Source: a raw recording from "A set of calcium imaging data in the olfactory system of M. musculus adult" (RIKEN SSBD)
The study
The authors use in vivo two-photon GCaMP imaging in adult mice to record sensory neurons, their axon terminals in olfactory bulb glomeruli, and mitral/tufted cells, comparing activity during nasal airflow and during odors at several dilutions.

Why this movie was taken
It is one trial of a series that also includes increased-airflow trials. The odor is amyl acetate 1:2000 (inferred from the file label). The tissue is olfactory bulb glomeruli, probably mitral/tufted cell dendrites (inferred); the GCaMP variant is not recorded. Artificial sniffing runs at one cycle per 0.6 s (inferred). Stimulus times are not recorded; onset at about 43 s is inferred from other trials, and the end is unknown. Both panels show the same 497 x 24 µm strip. Top: fluorescence in gray. Bottom: dF/F against the mean of 36-41 s, blurred by 4 µm (black no change; red, yellow, white increasing; blue, cyan decreasing). Frames are 0.106 s apart, each the mean of 3 scans, covering 36.0-63.9 s of a 70 s recording. Motion and bleaching are not corrected, so shifts can mimic signal changes.

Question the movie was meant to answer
Does fluorescence along the strip change around the odor period, and if so where, when and in which direction?

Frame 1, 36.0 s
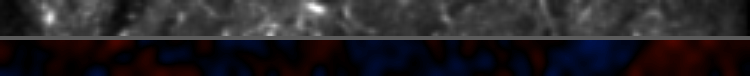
Each olfactory bulb glomerulus is a ball of neuropil where axons of sensory neurons expressing one odorant receptor release glutamate onto the apical tufts of mitral and tufted cells. Periglomerular and short-axon cells there add inhibition, so an odor can excite one glomerulus's output cells while suppressing another's. GCaMP, probably in the mitral/tufted dendrites here, brightens when spikes or synaptic input raise calcium. Sensory neurons also respond to airflow itself, so artificial sniffing likely keeps the glomeruli rhythmically active before any odor. Amyl acetate will test how odor input adds to, or cuts into, that background.

The network is now in its pre-odor state, and resting GCaMP fluorescence outlines fine processes and a few bright spots, perhaps dendrites or small somata, within dimmer neuropil. Calcium sits close to its baseline mean, with only faint rises and dips. The broadest are a weak rise at one end of the strip and a weak dip in the stretch beside it, each roughly 50–80 µm wide, about the size of a mouse glomerulus. They may be separate glomeruli at different points of ongoing or sniff-driven activity, but one frame cannot separate this from noise or tissue movement. Because the baseline already includes airflow, a later decrease could mean that airflow-driven activity is being suppressed.

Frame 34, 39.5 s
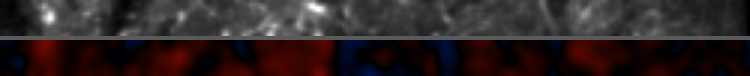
The glomerular network runs at its airflow-driven baseline: calcium rises and falls once every 0.6 s in most territories, and none moves into a lasting new state. The neuropil beyond the dark gap at one end, about 50 µm across, swings by roughly ±7%, with peaks near 37.1, 37.7, 38.3, 38.9 and 39.5 s. A fibrous patch beside a thin oblique process swings most, by about ±9%, and the long fibrous territory between the gap and the dim centre by about ±4%. Each artificial inhalation probably makes receptor axons release a little glutamate, and mitral/tufted tufts clear the calcium before the next one.

The glomeruli do not share this drive equally. The central neuropil barely follows the rhythm, while the neuropil at the end opposite the gap follows weakly and peaks 0.1–0.2 s later than the rest. Differences in size and timing between neighbors suit separate receptor inputs. They argue against movement of the whole tissue, which shifts sideways by only a fraction of a micrometer, although small rhythmic focus changes could still add to the swings. An odor response must exceed these swings or outlast several sniffs.

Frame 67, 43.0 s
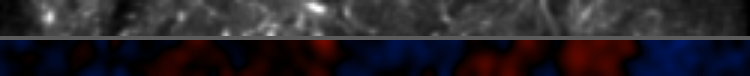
The glomerular layer still follows the airflow up to the inferred odor onset, with no sign yet of a new input. The fibrous patch beside the oblique process swings between about 10% above and 10% below its mean every 0.6 s, and its average over each sniff stays within about 2% of baseline. The dim neuropil next to it, at the end of the strip opposite the dark gap, swings less and peaks about 0.17 s later. At many moments, such as 42.3 and 43.0 s, one is therefore up while the other is down, across a fairly sharp border.

That fixed lag, repeated over many sniffs, suggests two glomeruli whose receptor axons respond at different phases of the airflow cycle, though differences in local inhibition could also shift the timing. A focus shift alone would have to act with a different delay on adjacent tissue. The only slower change is in the glomerulus beyond the gap, whose sniff average sags by about 4–6% near 42 s and partly returns, a small wander that a real odor response should exceed.

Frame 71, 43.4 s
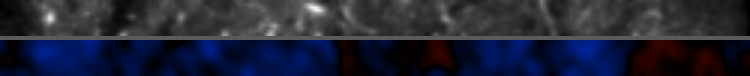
The glomerular layer completes one more ordinary airflow cycle just after the inferred odor onset, and no odor response is visible yet. GCaMP is above baseline in many patches at 43.1 s and below it along most of the strip by 43.3–43.4 s. The fibrous patch beside the oblique process falls from about +5% to −10%, and the glomerulus beyond the dark gap to −8 to −10%. Both lows are as deep as those in earlier sniffs and arrive on time, so calcium is probably just decaying between inhalations.

The dim neuropil at the opposite end and the dim central neuropil, about 80 µm across, sit near baseline or slightly above. The first normally peaks later in the cycle than the rest, and the second hardly follows airflow, so neither needs a new explanation. Odor-recruited inhibition would have to make the lows deeper than usual or carry them through the next upswing.

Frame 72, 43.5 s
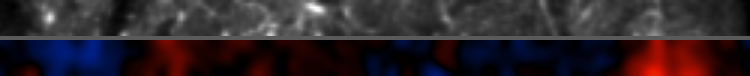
One patch of neuropil now breaks away from the shared fluctuations, probably as amyl acetate begins to drive its glomerulus. In the dim neuropil beyond the fibrous patch, GCaMP climbs within about 0.1 s from slightly above baseline to the strongest rise so far, across roughly 60 µm, about one glomerulus wide. The raw fluorescence brightens too, most along a short vertical process and the neuropil at its base. Sensory axons releasing glutamate together during an inhalation could make mitral/tufted tufts fire almost at once, giving this abrupt, confined calcium rise. The fibrous patch beside it only returns toward baseline, which again favors separate input. A focus shift is less likely to brighten one patch so strongly, but one frame cannot show that the rise lasts.

The broad dip at 43.3–43.4 s is not lasting suppression: most of the strip recovers to near or slightly above baseline. Only the neuropil at the far end, beside the dark gap, stays clearly low.

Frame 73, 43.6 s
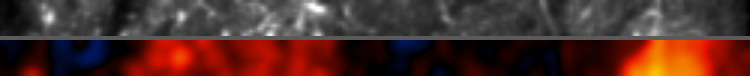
Amyl acetate is probably now recruiting mitral/tufted dendrites in more than one place, since calcium climbs further in the leading glomerulus and a second territory rises clearly. The leading patch strengthens to about 46% above baseline over roughly 60 µm, and its neuropil also brightens in raw fluorescence. The rise stops sharply on the side facing the fibrous patch and is much weaker toward the end of the strip. That confinement suits glutamate from one receptor's axons better than a focus shift, though one inhalation cannot show that the response lasts.

The bright fibrous neuropil between the dark gap and the dim centre turns from faintly to clearly positive, about 20%, with a peak at one bright spot, perhaps a dendrite or soma. At about 140 µm it may hold two or more glomeruli. Its apparent lag could mean lower receptor sensitivity, or only a smaller signal emerging later from the airflow swings.

The intervening centre stays near baseline, so recruitment is selective. The glomerulus beyond the gap is still slightly low on its gap-facing side, although its airflow upswing is due.

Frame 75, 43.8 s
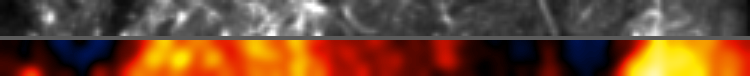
Amyl acetate input is probably still building in both recruited territories, as repeated mitral/tufted spikes or sustained glutamate input add calcium faster than it is cleared. The leading glomerulus reaches about 80% above baseline and the fibrous territory about 53%, across its roughly 140 µm and not only at the bright spot. Scaled to their own size the two rises run nearly together, so the second territory is weaker rather than later. The signal also spreads from the leading glomerulus to the strip's end, where a round spot brightens.

The central neuropil joins weakly, mostly at 43.8 s. That could be modest dendritic input or out-of-focus light from active neighbors.

The glomerulus beyond the dark gap behaves unusually. Its airflow upswing is due at about 43.7 s, yet its gap-facing side stays 2–4% below baseline through 43.8 s. Inhibition recruited by the active glomeruli could cancel this cycle, although one missed upswing is thin evidence. The fibrous patch beside the leading glomerulus dips only as it does after every inhalation, so it gives no sign of lateral inhibition.

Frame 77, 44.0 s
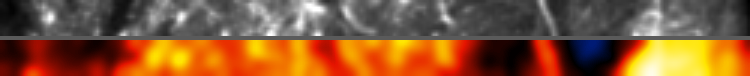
Amyl acetate probably now drives a third glomerular territory. Calcium in the central neuropil climbs from about 17% at 43.8 s to about 52% by 44.0 s, level with the fibrous territory, across roughly 75–95 µm. The fibrous territory meanwhile peaks at 43.9 s and begins to fall, and a narrow, less active seam separates the two, so spillover light cannot explain the rise. It fits separate mitral/tufted tufts recruited about 0.2–0.3 s after the leading glomerulus. A less sensitive receptor, slower local circuits or a later airflow phase could cause the delay; all three onsets fall within one 0.6 s sniff.

The leading glomerulus still climbs, to about 100%. The oblique process brightens along its length to about 30%, perhaps a dendrite carrying calcium, while neuropil just before it stays near baseline.

The glomerulus beyond the dark gap stays flat until 43.9 s, right through its usual upswing, and then starts to rise at 44.0 s. Brief inhibition may have held it back. The fibrous patch's low at 43.9 s is no deeper than its ordinary sniff trough.

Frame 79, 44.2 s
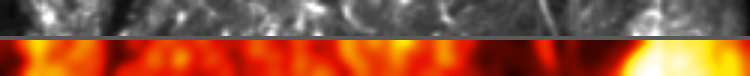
A fourth glomerular territory is probably recruited now, as calcium surges in the neuropil beyond the dark gap. GCaMP there is just rising at 44.0 s, reaches about 30–40% at 44.1 s and about 45–55% at 44.2 s, across roughly 50 µm. The raw neuropil brightens as well while the gap stays weak, so a confined dendritic response is likelier than a focus shift. Its onset trails the leading glomerulus by about 0.5 s, close to one sniff, and follows a skipped airflow upswing, so a second inhalation, release from brief inhibition or a slow circuit could each explain it. The glomerulus is not inherently slow: in the companion increased-airflow trial it rises together with the fibrous territory in the first cycle.

Meanwhile the fibrous territory falls to about 35%, as expected if calcium clears faster than its input renews it, or if inhibition catches up. The central territory holds near 47%. The leading glomerulus averages nearly 120%, with its brightest part at the display limit.

The fibrous patch rises to about 13% on its normal sniff schedule, slightly higher than before the odor, so surround inhibition is not evident there.

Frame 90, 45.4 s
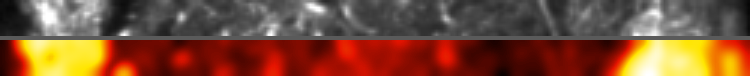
The odor response now splits into sustained and transient glomeruli. The glomerulus beyond the dark gap keeps climbing, most steeply until about 44.9 s, and reaches its peak of about 85–95% at 45.4 s. The leading glomerulus peaks near 120% between 44.3 and 44.9 s, locally at the display limit, then starts to slip while pulsing with each sniff. Both outlast two further sniffs, which makes odor-driven activity much more convincing; their mitral/tufted tufts probably get renewed receptor input with each inhalation.

The fibrous territory falls to about 15% by 44.6–44.7 s, while the central one holds near 45–50% until then and drops to about 22% by 45.4 s. Weaker input, receptor adaptation or recruited inhibition could each end these responses. One small spot on the fibrous side of the gap does neither: it began rising with the fibrous territory, before the far glomerulus, and now keeps climbing. It is perhaps a juxtaglomerular cell or dendrite with its own time course.

The fibrous patch keeps its usual 0.6 s swing, and its lows at 44.6 and 45.2 s are shallower than before the odor, which argues against sniff-phased inhibition caused by the odor.

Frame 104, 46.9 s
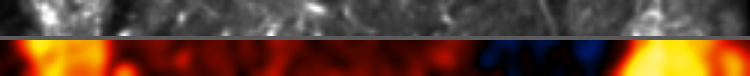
Both sustained glomeruli have begun to lose calcium, while the weaker territories fade further. Averaged over each sniff, the leading glomerulus slips from about 100% at 45.5 s to 86% by 46.9 s, and the glomerulus beyond the dark gap from about 85% to 68%. The far glomerulus thus loses a larger share, and similarly on its gap-facing and outer sides. Receptor adaptation or growing inhibition is likelier than odor offset, because both stay strongly active and pulse with every sniff, the leading one by about ±10%. That pulsing suggests each inhalation still delivers odor to the epithelium and glutamate to the tufts.

The small spot across the gap peaks near 45.9 s and falls only slightly, keeping its own time course. The fibrous and central territories sink to about 11–12%.

Neuropil on both sides of the oblique process dips near 45.7, 46.3 and 46.9 s and recovers between. These are its ordinary sniff troughs, and its average stays slightly above the pre-odor level, so no surround inhibition is evident.

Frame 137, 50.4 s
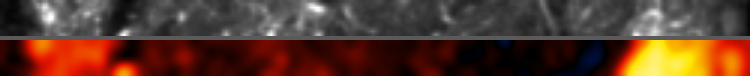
The odor response weakens steadily in both strong glomeruli, fastest in the far one. Averaged over each sniff, the glomerulus beyond the dark gap falls from about 68% at 47.0 s to about 40% by 50.4 s, and the leading glomerulus from 86% to about 70%, while it still swings by about ±11% with each inhalation. Odor input therefore probably continues. Receptor adaptation or growing inhibition would give such smooth losses over several sniffs, with weaker odor-receptor binding perhaps making the far glomerulus easier to silence. A small patch at its outer side stays brighter than the rest, so its dendrites may not all decline alike.

The small spot across the gap declines little, to about 40%, so its calcium is not simply copying that glomerulus; it may belong to a separate cell.

The fibrous territory fades toward baseline, but the central one settles at a small, steady level of 8–10%, perhaps a weak sustained response. Neuropil around the oblique process keeps its regular sniff swings about an unchanged average, so it shows neither excitation nor sustained inhibition.

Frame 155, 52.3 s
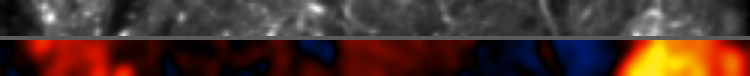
The odor has shifted when each glomerulus is active within the sniff, while the responses go on weakening. Beyond the dark gap, GCaMP peaks near 50.7, 51.3 and 51.9 s, about 0.1 s before the fibrous patch. Before the odor the same glomerulus peaked about 0.06 s after that patch, so its calcium now crests about 0.17 s earlier in the cycle. The leading glomerulus peaks near 50.9, 51.5 and 52.1 s, also earlier than before by about 0.08 s, but still a third of a cycle after the far one. The two therefore often move in opposite directions.

The patch keeps its own phase, and increased airflow alone does not advance the far glomerulus in the companion trial, so movement is a poor explanation. Stronger receptor drive could bring tufts to threshold sooner after inhalation; mitral cells are known to signal excitation by such phase advance [PMC7378796].

From 50.5 to 52.2 s the far glomerulus falls from about 40% to 25–30% and the leading one from about 70% to 62%. The central territory holds near 9%. The patch averages 2–3% below baseline, a hint of weak suppression.

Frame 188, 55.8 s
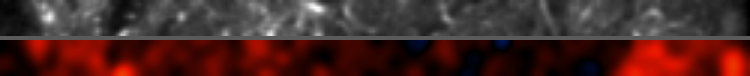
The leading glomerulus abruptly loses most of its drive, probably because the odor has ended. From 52.3 to 55.1 s it pulses steadily between about 50% and 73%, with little net decline, then falls from 72% at 55.1 s to about 21% by 55.8 s. The raw neuropil dims as well while its processes stay recognizable, and no earlier sniff trough went so deep. Without renewed sensory glutamate, mitral/tufted tufts would stop firing and clear calcium. In the companion increased-airflow trial the response also ends at about 55.5 s, which suggests a shared stimulus schedule. Sudden inhibition remains possible until later sniffs show whether the response returns. A round spot at the outer edge falls less, from 37% to 26%, perhaps a cell with slower clearance.

The far glomerulus shows no such step. It declines gradually from about 28% to 15–20%, still pulsing at its advanced phase, as adaptation or inhibition would give. The spot across the gap stays active at about 30–40%. The fibrous territory brightens briefly near its bright spot at 55.6 s, to about 14%, perhaps a small off-response or rebound, though it lasts only part of one sniff.

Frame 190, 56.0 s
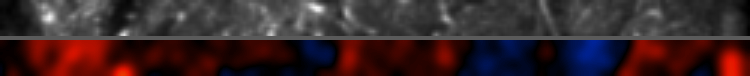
The leading glomerulus keeps losing calcium with no new sniff-driven rise yet, as expected if odor input has stopped and its mitral/tufted dendrites are clearing what remains. GCaMP falls in even steps from about 21% to 16% and 8% by 56.0 s, leaving a weak signal with patches near baseline at its outer side. The round spot at its outer edge dims more slowly, from 26% to 21%, so it probably belongs to a separate or slowly clearing cell.

Neuropil on both sides of the oblique process drops below baseline together, deepest in the fibrous patch at about −9%. This is its ordinary trough, on schedule and no deeper than before the odor, so it is not evidence of inhibition outlasting the odor. A smaller dip appears at the bright end of the fibrous territory. The far glomerulus is already on its upswing by 56.0 s, as its earlier position in the sniff cycle predicts, so airflow continues to drive it.

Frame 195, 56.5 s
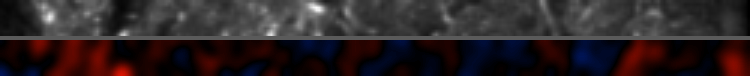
The glomerular network completes about one airflow cycle without its strongest odor response returning, which strengthens the case that odor input has ended. The leading glomerulus stays at only 4–8% from 56.0 to 56.5 s, mostly along its inner edge, so its mitral/tufted dendrites probably receive no renewed burst of sensory glutamate. The central territory loses the small signal it had kept through the odor, falling from about 8% to near baseline, as if the same input had stopped. The round spot dims by about half but still outlasts the surrounding neuropil.

The far glomerulus instead rises to about 20–27% around 56.1–56.2 s, then falls to a patchy 5–10% by 56.5 s. Airflow alone may still drive its tufts, since residual odor should also have re-excited the leading glomerulus.

Neuropil around the oblique process rises to 6–10% at 56.2–56.3 s, then dips again by 56.5 s, its usual sniff swing, so it shows no lasting suppression after the odor.

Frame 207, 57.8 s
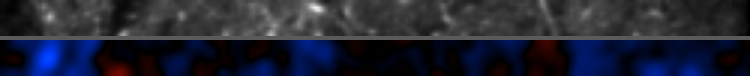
The two glomeruli that responded longest to the odor now sink below their pre-odor calcium level, a possible after-suppression of their airflow-driven activity. The far glomerulus rises once more at 56.7 s, about one sniff after its last peak, then drops below baseline by 57.1 s. Its gap-facing side recovers briefly at 57.3 s, but the neuropil around its brightest spot stays low and falls furthest at 57.8 s, dimming in raw fluorescence too. The leading glomerulus is still weakly positive at 56.9 s, but much of it is below baseline from 57.3 to 57.8 s.

Fibers beside the oblique process instead dip at 56.5, 57.1 and 57.8 s and recover between, matching the sniff rhythm or linked movement. Because they recover, uniform bleaching cannot explain the lows elsewhere. Adapted receptors, reduced glutamate release or lingering inhibition could cause these, though slow tissue drift remains possible. My 56.5 s doubt about lasting inhibition therefore holds for the fibers, less so for the odor-driven glomeruli. The small spot across the gap stays positive, again behaving independently.

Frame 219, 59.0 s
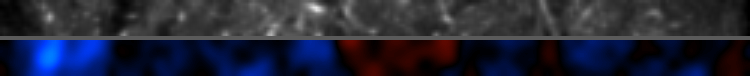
The far glomerulus now shows a suppression that survives successive sniffs, making it the best evidence so far for reduced calcium after the odor. Around its brightest spot GCaMP falls from about −17% at 58.0 s to −26% or lower by 59.0 s, averaged over the sniff. Its gap-facing side nearly recovers at 58.0–58.1 s, but then falls to about −15% and misses the next upswing at 58.6 s, when the fibrous patch turns 12% positive. The airflow rhythm itself is thus fading in this glomerulus while its neighbors keep theirs. Adapted receptors or lingering inhibition could blunt its airflow-driven input; local drift alone would lower brightness but would not easily remove the rhythm.

The leading glomerulus instead climbs from about −6% at 58.4 s to near baseline by 59.0 s, partly on its own sniff upswing, so its after-suppression looks much shallower. The fibrous patch rises at 58.0 and 58.6 s and dips between, at its pre-odor size and phase. The central territory turns weakly positive, most clearly from 58.4 s, while the spot across the gap fades to baseline, ending its separate activity for now.

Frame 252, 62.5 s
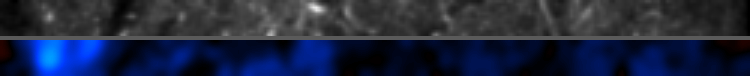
The far glomerulus settles into a lasting low-calcium state and almost stops following the airflow, while most of the network stays close to its pre-odor level. GCaMP there levels off near −30% at its brightest spot and −20% on its gap-facing side, now below baseline for about 5 s. Its sniff swing is only 1–2%, against about 7% before the odor, while the fibrous patch still swings by ±9%. Airflow therefore reaches the epithelium but hardly reaches these tufts. Receptor axons still adapted, or inhibited so that they release less glutamate, would explain both the low level and the lost rhythm; persistent local inhibition is another possibility. Slow focus drift around a bright spot could exaggerate the low, but the spot keeps its place and the low ends at the dark gap.

The fibrous territory settles 6–8% below baseline, a weaker but similar change. The central territory ends near baseline. The leading glomerulus wanders between about −2% and −6% with its pre-odor rhythm intact, so its suppression is slight. Uniform bleaching is unlikely, since the central and oblique neuropil stay within a few percent of baseline.

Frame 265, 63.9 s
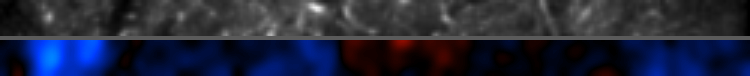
The far glomerulus ends the movie still suppressed, with calcium about 30% low at its bright spot and 18% low toward the gap, more than 6 s after its odor response ended. It also still lacks most of its airflow rhythm, while fibers beside the oblique process swing by about ±9%, up at 62.8 and 63.4 s and down between. The rest of the network has recovered its drive, so this glomerulus probably receives less glutamate from adapted or inhibited receptor axons, or is held down locally. In other mice, odor lasting 30 s reduced later glomerular responses for minutes, largely through receptor-neuron adaptation [PMC4585128].

The central territory regains a weak, patchy positive signal from 62.7 s. The fibrous territory next to it stays about 6% low, with a sharp border that suits separate input and argues against uniform bleaching. The leading glomerulus ends weakly low but keeps its rhythm.

A fall after stimulation is not specific to odor. In the companion increased-airflow trial the far glomerulus also ends low, though only by about 9–15% and with most of its rhythm kept, and the leading one falls by about 15%. The deeper, rhythm-free state here may be the odor's addition. One trial of each leaves the cause open.

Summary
Each olfactory bulb glomerulus pools axons carrying one odorant receptor onto mitral/tufted dendrites, while local interneurons add inhibition. GCaMP, probably in those dendrites, reports the calcium that results. Until 43.4 s most territories pulsed with the 0.6 s artificial sniff, by up to ±9%, each at its own phase. At 43.5 s calcium surged in one glomerulus about 60 µm wide, and the fibrous territory rose almost together with it. The central territory followed 0.2–0.3 s later. The glomerulus beyond the dark gap skipped one airflow upswing, then rose from 44.0 s, probably as amyl acetate input recruited each. The fibrous response fell within 0.7 s and the central one within about 1.5 s, leaving small remnants. The far glomerulus peaked at 45.4 s (85–95%) and declined steadily to about 17% at 55 s, consistent with adaptation or inhibition. The leading one peaked near 120%, eased to about 60%, and collapsed between 55.1 and 56.0 s, probably because the odor ended. From about 57 s the far glomerulus fell below its pre-odor level and almost lost its sniff rhythm, and it was still low at 63.9 s.

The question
Fluorescence changes around the inferred odor period, and the changes differ by place. Strong increases appear in the leading glomerulus (43.5 to about 56 s) and the far one (44.0 to about 57 s). The fibrous and central territories give large brief increases (50–60%) and then weak ones; the central remnant also ends with the odor. No clear decrease occurs during the odor. The repeated dips around the oblique process are ordinary sniff troughs, with an average at most about 3% low near 51–53 s. In the companion increased-airflow trial the fibrous patch there does fall at once, to about −19%. The clearest decrease comes after the odor in the far glomerulus, with a weaker one in the fibrous territory. The movie answers well where, when and in which direction, but odor times are inferred and this is a single trial.

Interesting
1. During the odor the far glomerulus crests about 0.17 s earlier in the sniff than before, and the leading one about 0.08 s earlier, while the fibrous patch keeps its phase. Increased airflow alone does not advance the far glomerulus. Mitral cells are known to use phase advance [PMC7378796], so odor may be coded here in timing as well as size. Confidence in the shift is good, but the cause is open. Faster imaging of identified mitral and tufted cells with recorded airflow, over several concentrations, would test it.

2. After the odor the far glomerulus stays 20–30% low and its airflow rhythm falls from about ±7% to 1–2%. After increased airflow it is only 9–15% low and keeps most of its rhythm. Loss of rhythm points to reduced receptor input or local inhibition more than to focus drift. Confidence is moderate. Imaging sensory axons and dendrites together, with presynaptic GABA-B blockers, would separate adaptation from inhibition.

3. The far glomerulus misses one airflow upswing at about 43.7 s before responding, yet in the airflow trial it responds at once. Faster glomeruli may briefly inhibit it and delay its odor onset. Confidence is low, because it is a single cycle. Repeats at several sniff phases, or silencing short-axon cells, would test it.

